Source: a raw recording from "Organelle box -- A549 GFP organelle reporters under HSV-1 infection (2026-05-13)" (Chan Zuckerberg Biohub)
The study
Live A549 human lung adenocarcinoma cells, each well carrying one GFP-tagged organelle marker, are left uninfected or given mCherry-tagged herpes simplex virus 1 (HSV-1) at MOI 3 and imaged by spinning-disk confocal.

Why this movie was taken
It is one of 15 infected fields with this marker, alongside 8 uninfected fields (well A5), in a collection covering eight organelle markers; it was not chosen for what it shows. Four panels show one field: top left, GFP-RPL36 (ribosome marker), maximum projection; top right, label-free phase, one plane; bottom left, the virus's mCherry, which fills infected cells, one plane; bottom right, Hoechst (DNA), one plane. There are 8 frames, 3 h apart, from 0 to 21 h after virus was added; 0.352 µm per pixel. Cells can move, divide or detach unseen between frames. The GFP projection may not span the whole cell depth, and single planes miss out-of-focus material. Fluorescence is shown at fixed contrast with gamma 0.7, and the brightest parts can saturate. Bleaching, drift and focus are uncorrected. Fields of one well may overlap and are not independent replicates.

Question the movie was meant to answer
Do the ribosome marker, the nuclei and cell shape change over 21 h after HSV-1 is added, and how does any change relate to the viral mCherry signal?

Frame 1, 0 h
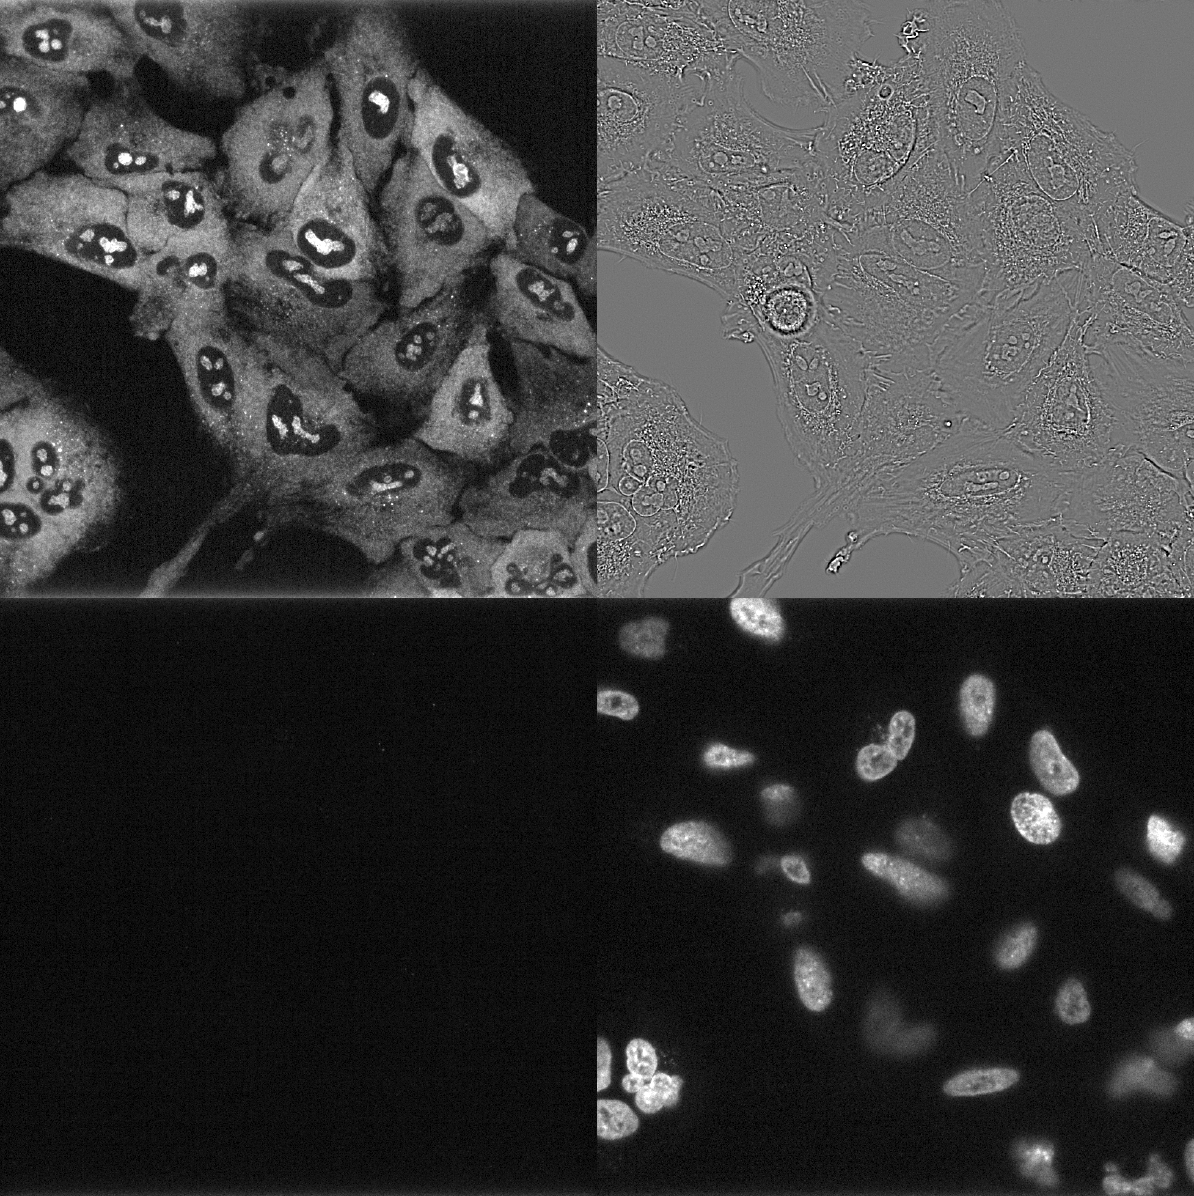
These A549 lung epithelial cells are making ribosomes normally, and infection has no visible effect yet. RPL36 is a protein of the large ribosomal subunit: it is made in the cytoplasm, imported into the nucleus, assembled with rRNA in the nucleolus and exported within the subunit. GFP-RPL36 follows that route here, concentrating in compact, often multiple or elongated nucleoli and filling the cytoplasm, while the nucleoplasm between them stays dark because little of the protein lingers there. The tagged protein could also include some not built into ribosomes, and its level differs between cells.

HSV-1 will test this system because it needs host ribosomes for its proteins but transcribes and replicates its DNA in the nucleus. In other work, its replication compartments enlarge there, push chromatin aside and alter nucleoli, and infected cells often round up.

At 0 h there is no mCherry above background, as expected before viral gene expression; this does not tell us which cells virions have reached. Most cells are flat and spread, with intact oval Hoechst-stained nuclei. Several already have lobed or multiple nuclei, notably the large cell at the island's lower-left side, and one rounded body sits on the layer, so such irregularities cannot later be credited to virus automatically.

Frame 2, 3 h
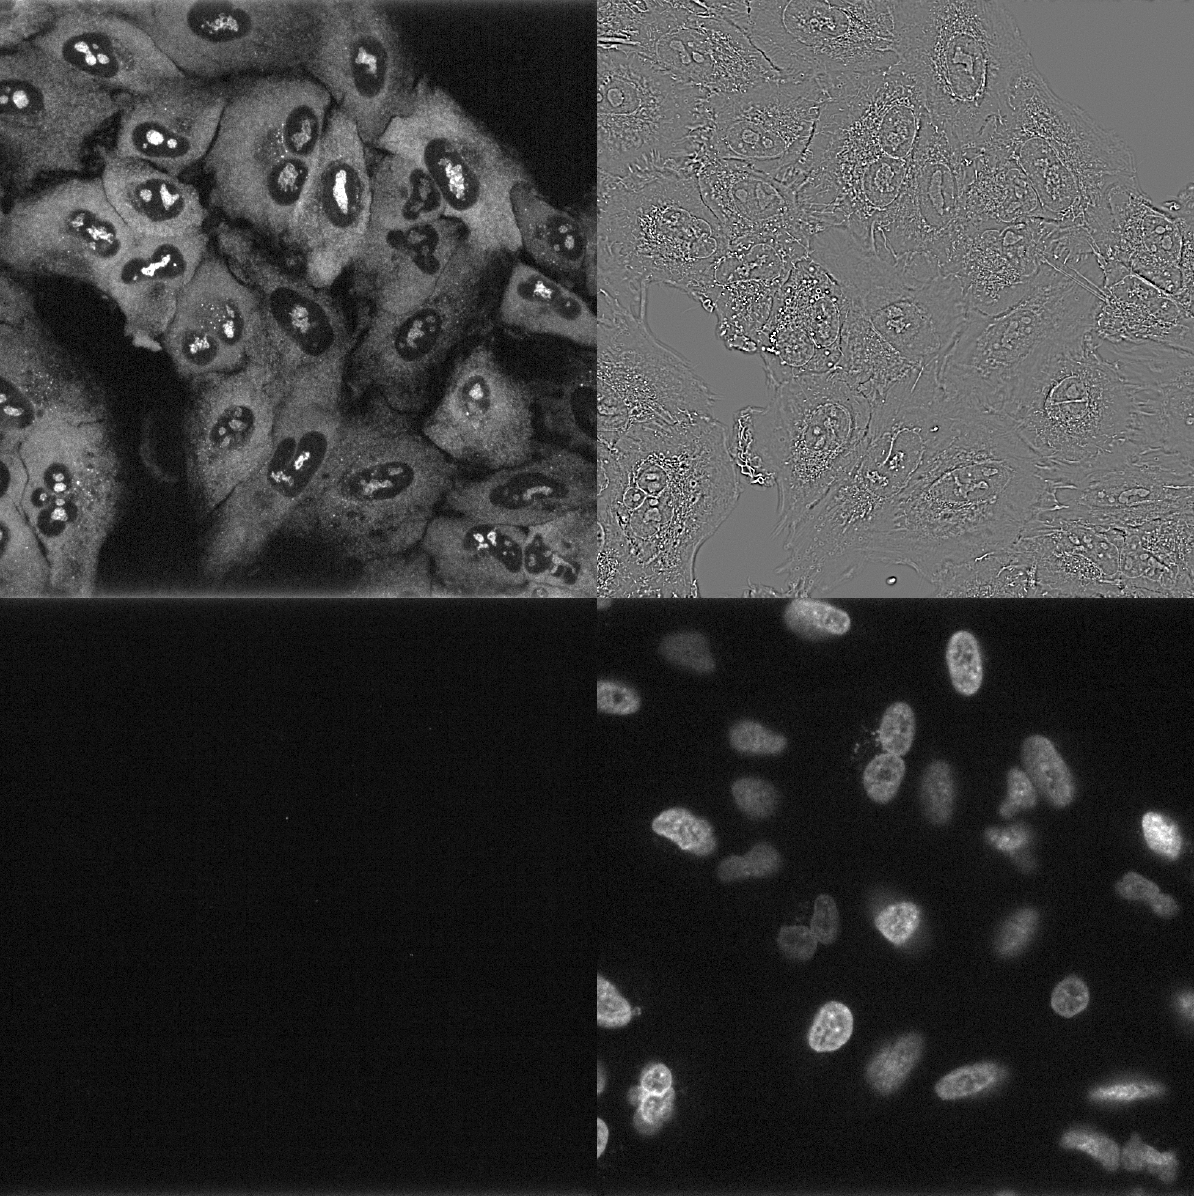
The cells are still behaving as an active epithelial layer, with no detectable viral output: mCherry remains at background. Any virus that has entered could be in early gene expression at 3 h, with too little reporter to see, so this does not show that the cells are uninfected.

RPL36 still concentrates in nucleoli, against dark nucleoplasm and a filled cytoplasm, so its distribution is essentially preserved. A few nucleoli look more granular, as in the large cell near the upper-right edge, but one interval cannot separate this from ordinary reshaping.

Cells migrate and spread, partly closing the gap between the island and its lower-left neighbour. In the upper-right interior, one oval nucleus appears to have been replaced by two adjacent, lobed ones, probably an unseen division with daughter nuclei still reshaping. The rounded body is gone from its site, where a flat, two-nucleus cell now lies; whether it settled or detached is unknown. Hoechst brightness changes are not interpretable here because nuclei shift through the single plane.

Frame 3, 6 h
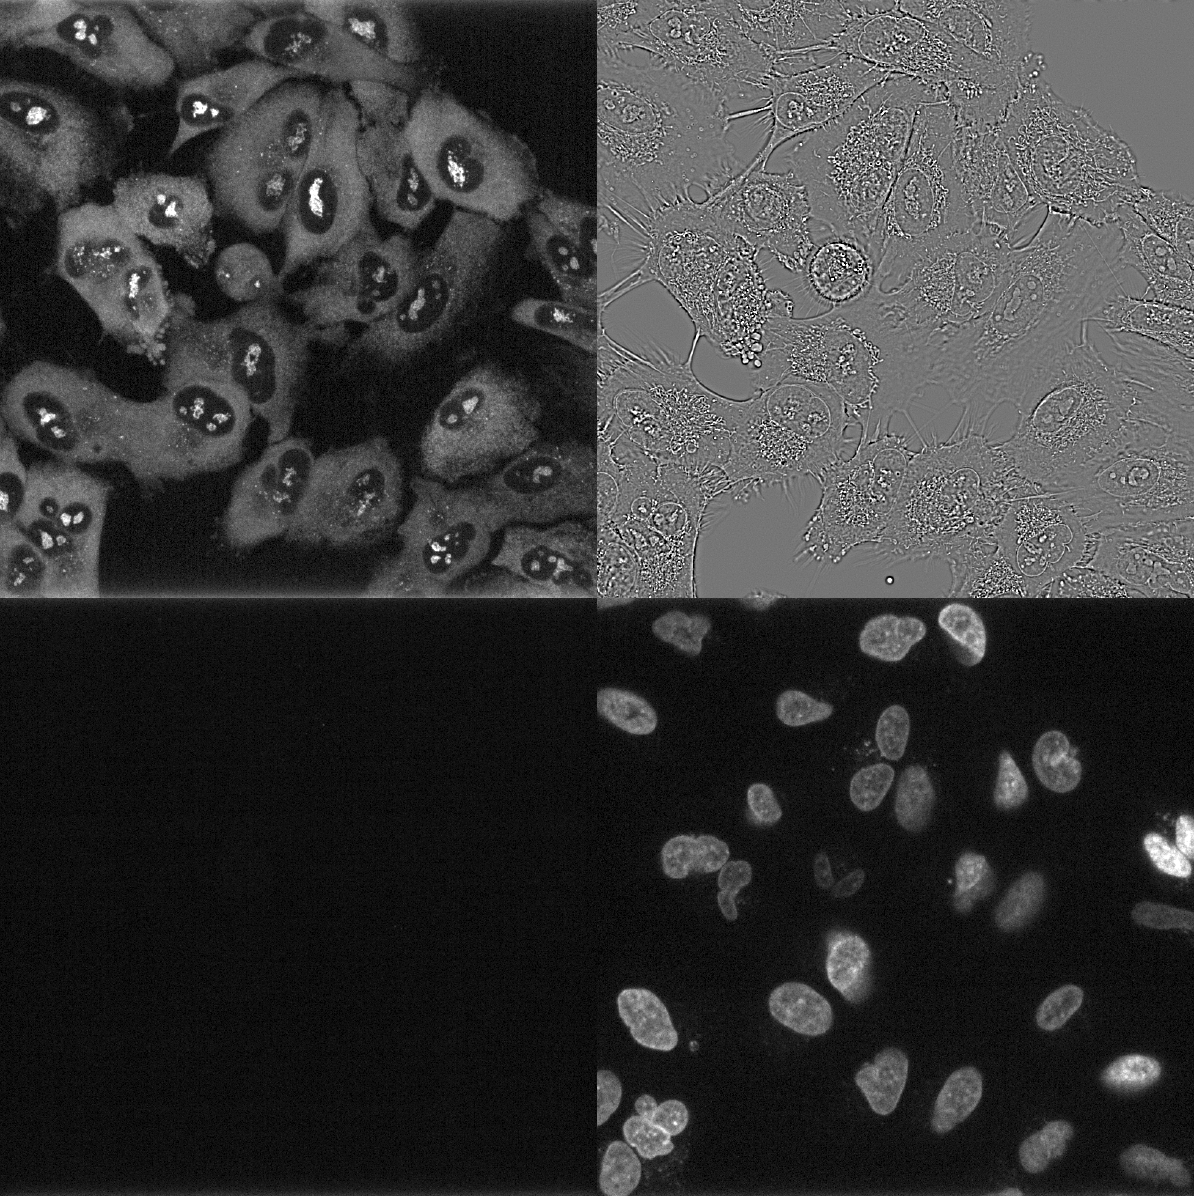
The cells are losing their flat, continuous arrangement, and the first viral gene expression is just detectable in one of them. Several pull in their bodies, opening gaps within the island and leaving thin retraction fibres, and one cell on its left side has a beaded, blebbing edge; the RPL36-filled area falls from about 78% to 68% of the field. Uninfected fields spread further over the same 3 h, so ordinary migration or imaging stress is an unlikely main cause. Early infection that weakens adhesion against continued actomyosin pull is the probable one. It is not uniform: one lower-left cell spreads into contact with the island while the multi-lobed cell beside it pulls back.

The flat two-nucleus cell inside the island has probably rounded up, and it is the only cell with mCherry, barely above background. Two small, faint nuclei persist in it without condensed chromosomes, arguing against metaphase; together with the reporter this points to early infection. Its RPL36 shows only a few small bright spots where both nuclei held large nucleoli at 3 h, so nucleolar loss may have begun, though rounding hampers comparison with flat cells.

Elsewhere RPL36 still marks bright nucleoli, with no uniform redistribution. The upper-right cell's nucleus is newly notched. The probable daughter nuclei now seem to lie in separate cells, supporting a completed division.

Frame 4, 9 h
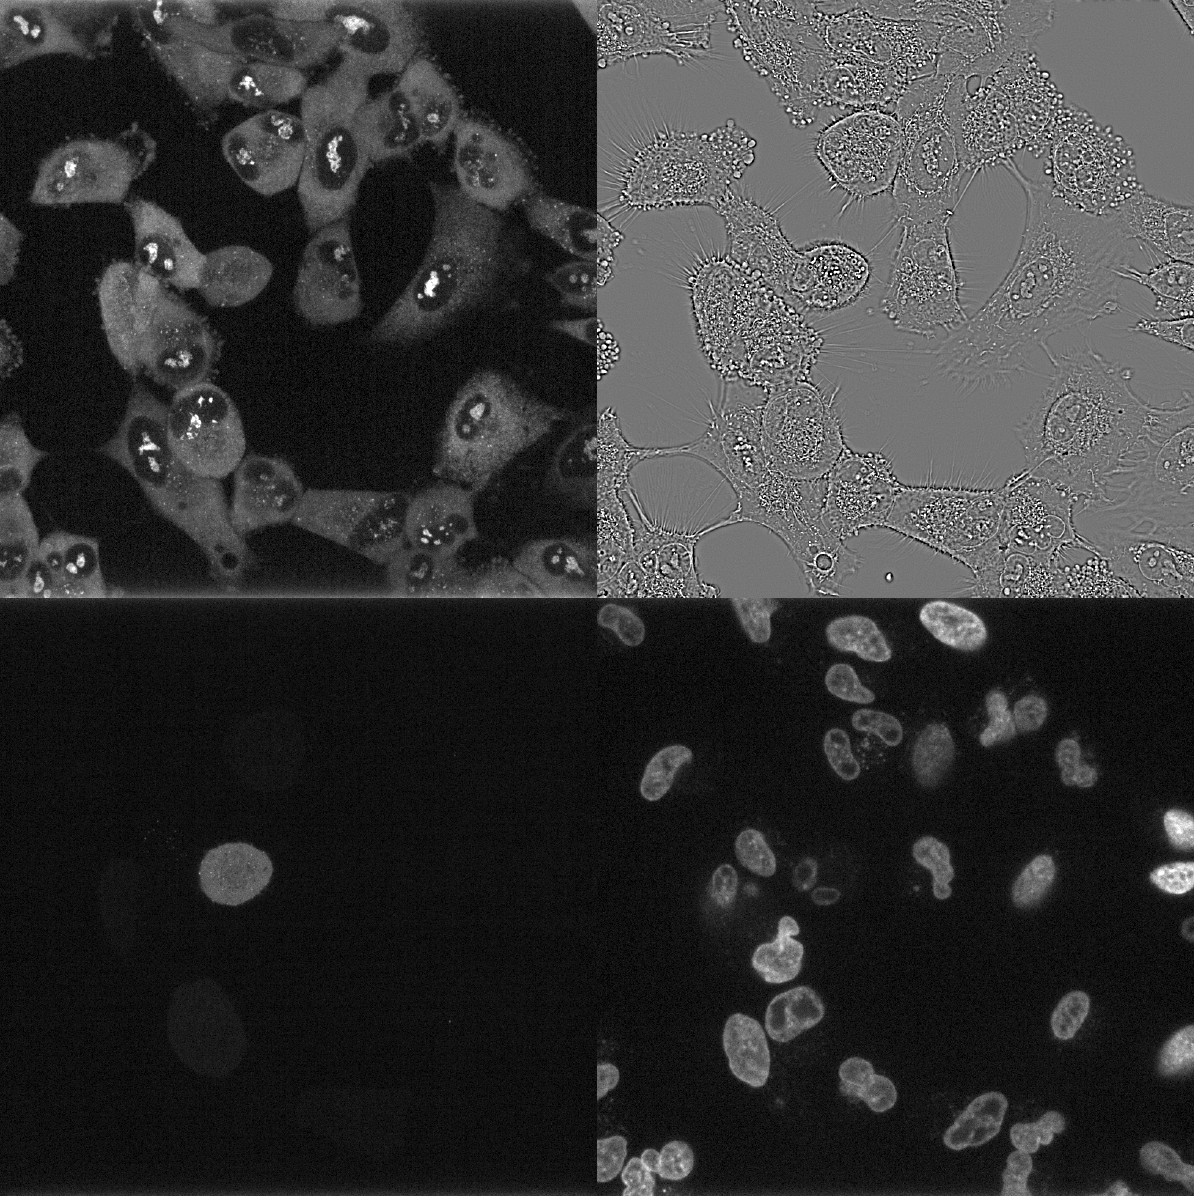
The infection is now unmistakable: viral gene expression is strong in the rounded two-nucleus cell and just detectable in about four others. Hoechst outlines the rounded cell's small nuclei as hollow rings, and RPL36 is nearly uniform without bright nucleoli, suggesting marginated chromatin and nucleolar disruption.

The weakly mCherry-positive cells are at different stages. Some keep bright RPL36 nucleoli, including one in the lower-left cluster whose enlarged Hoechst-poor areas are probably replication compartments; nucleoli may contribute. A smooth cell at the left of that cluster already lacks bright nucleoli although its mCherry is equally faint. Another, a binucleate cell near the top, has rounded, and its oval nuclei have become bean-shaped.

Retraction has spread much further, with wide gaps, retraction fibres and blebbing; cells filled about 68% of the field at 6 h and now fill about half. Many mCherry-negative cells retract or have lobed nuclei too. Because uninfected fields go on spreading over this interval, shape change in these cells probably reflects infection that precedes detectable reporter, though individual lobed nuclei also occur without virus. The large cell right of centre stays spread with bright nucleoli, showing how asynchronous the response is.

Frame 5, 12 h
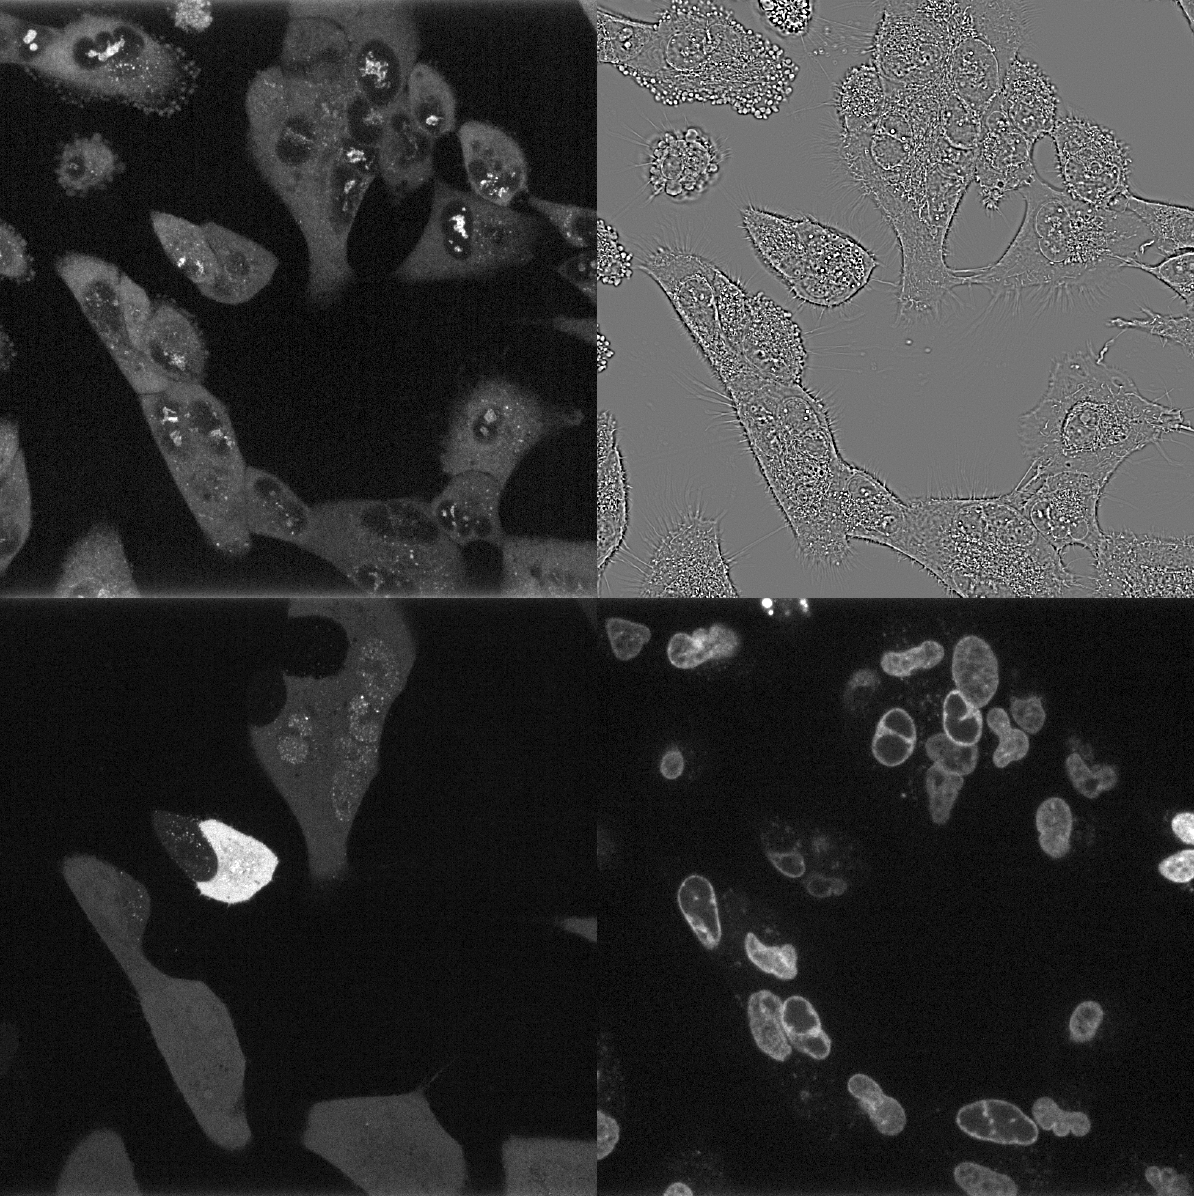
The infection has moved into strong viral gene expression, and cells that were barely mCherry-positive are now remodelling their nuclei. In the top group, the binucleate cell's two nuclei have become hollow, with Hoechst confined to rims and bridging strands, probably because expanding replication compartments pushed chromatin outward. RPL36 is dim in them.

Infected cells also appear to be fusing. Similar mCherry surrounds those nuclei and neighbouring ones that retain textured chromatin and bright RPL36 nucleoli, so nuclei within one mCherry-positive territory are at different stages; likewise, a hollow nucleus and a less altered one now share the lower-left cell. Viral glycoproteins probably drive this, though overlap is possible. The most strongly mCherry-positive cell has a sharp border with its dim neighbour, so those two remain separate. That neighbour already has a hollow, rim-stained nucleus, with bright RPL36 clumps still beside or within it, although its cytoplasmic mCherry is low: nuclear remodelling can run ahead of both reporter and nucleolar loss.

mCherry-positive regions are mostly broad and smooth-edged, so the earlier rounding was not a fixed endpoint. Meanwhile an mCherry-negative cell has rounded and blebbed around a small nucleus, and a body at the top edge contains intensely Hoechst-bright fragments, suggesting apoptosis, through abortive infection or stress.

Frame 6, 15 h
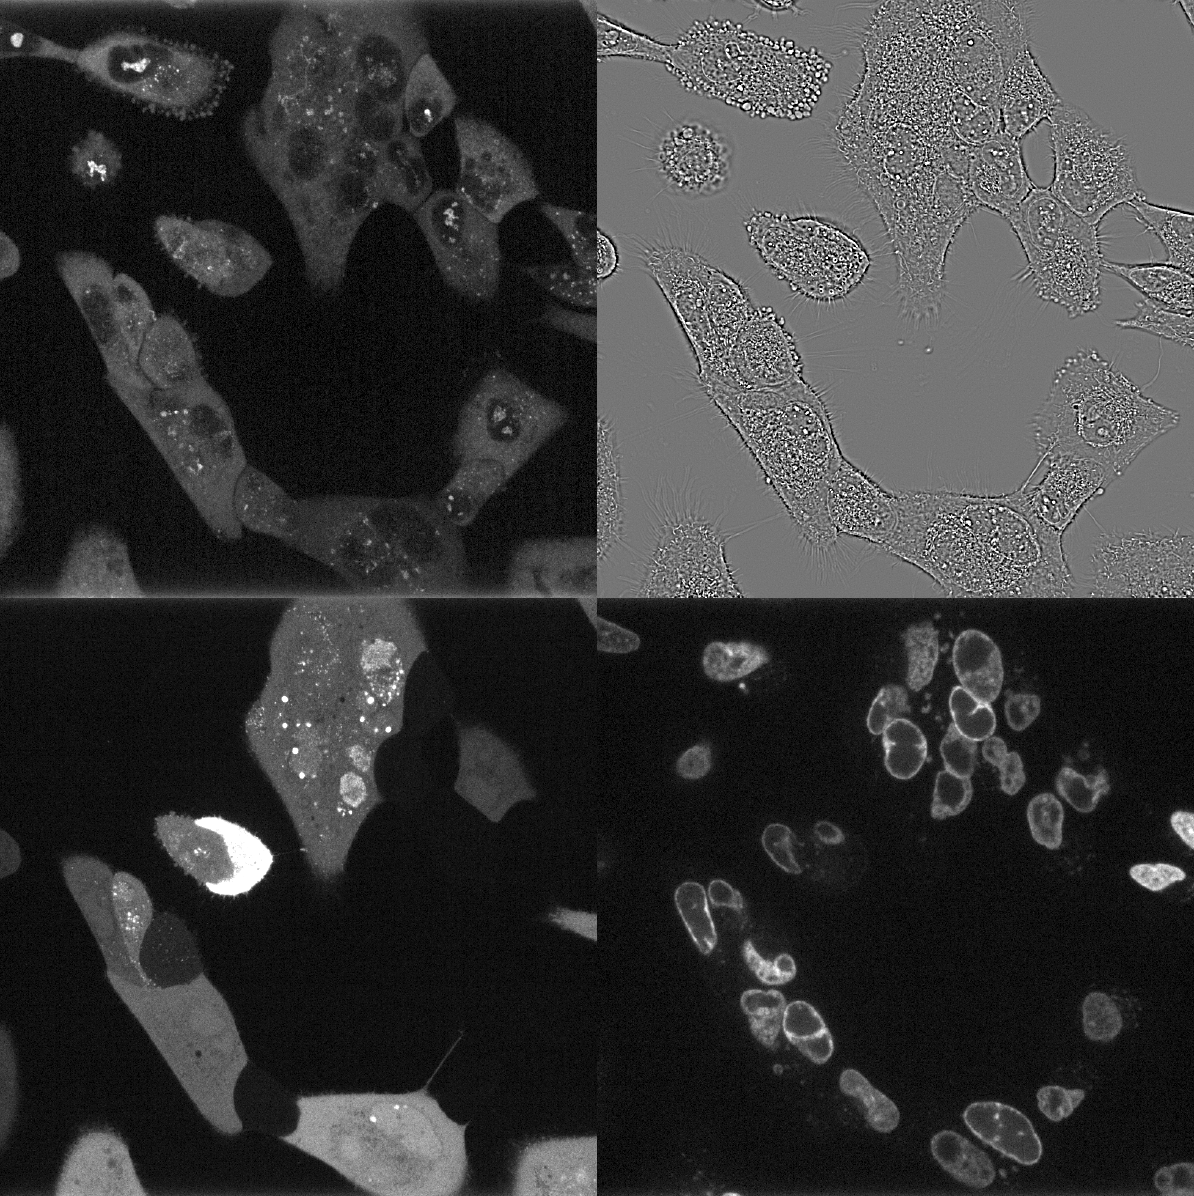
Infection is now acting across shared cytoplasm. The top syncytium has enlarged: two neighbours that excluded mCherry at 12 h have been absorbed into one continuous mCherry-positive territory, strengthening the case for fusion over overlap. Several of its nuclei that still held bright RPL36 nucleoli have turned dark, with Hoechst retreating to rims, probably because viral proteins or genomes from advanced partners reached them. mCherry is brighter in patches at some nuclei, and round puncta have appeared in the cytoplasm, possibly vesicles or aggregates.

RPL36 persists in the cytoplasm, so nucleolar loss is not wholesale loss of the protein, though translation is not measured here. The cell right of the syncytium becomes mCherry-positive as its nucleoli, already broken into pieces at 12 h, dim. The neighbour of the brightest cell, whose nucleus was hollow before, now gains mCherry and loses most of its bright RPL36 clumps, yet their border stays sharp, so fusion is selective. The lower-left dim cell loses bright nucleoli while mCherry remains low, so disruption can precede strong reporter expression. By contrast, the blebbing upper-left cell and the spread right-hand cell, both mCherry-negative, keep bright nucleoli.

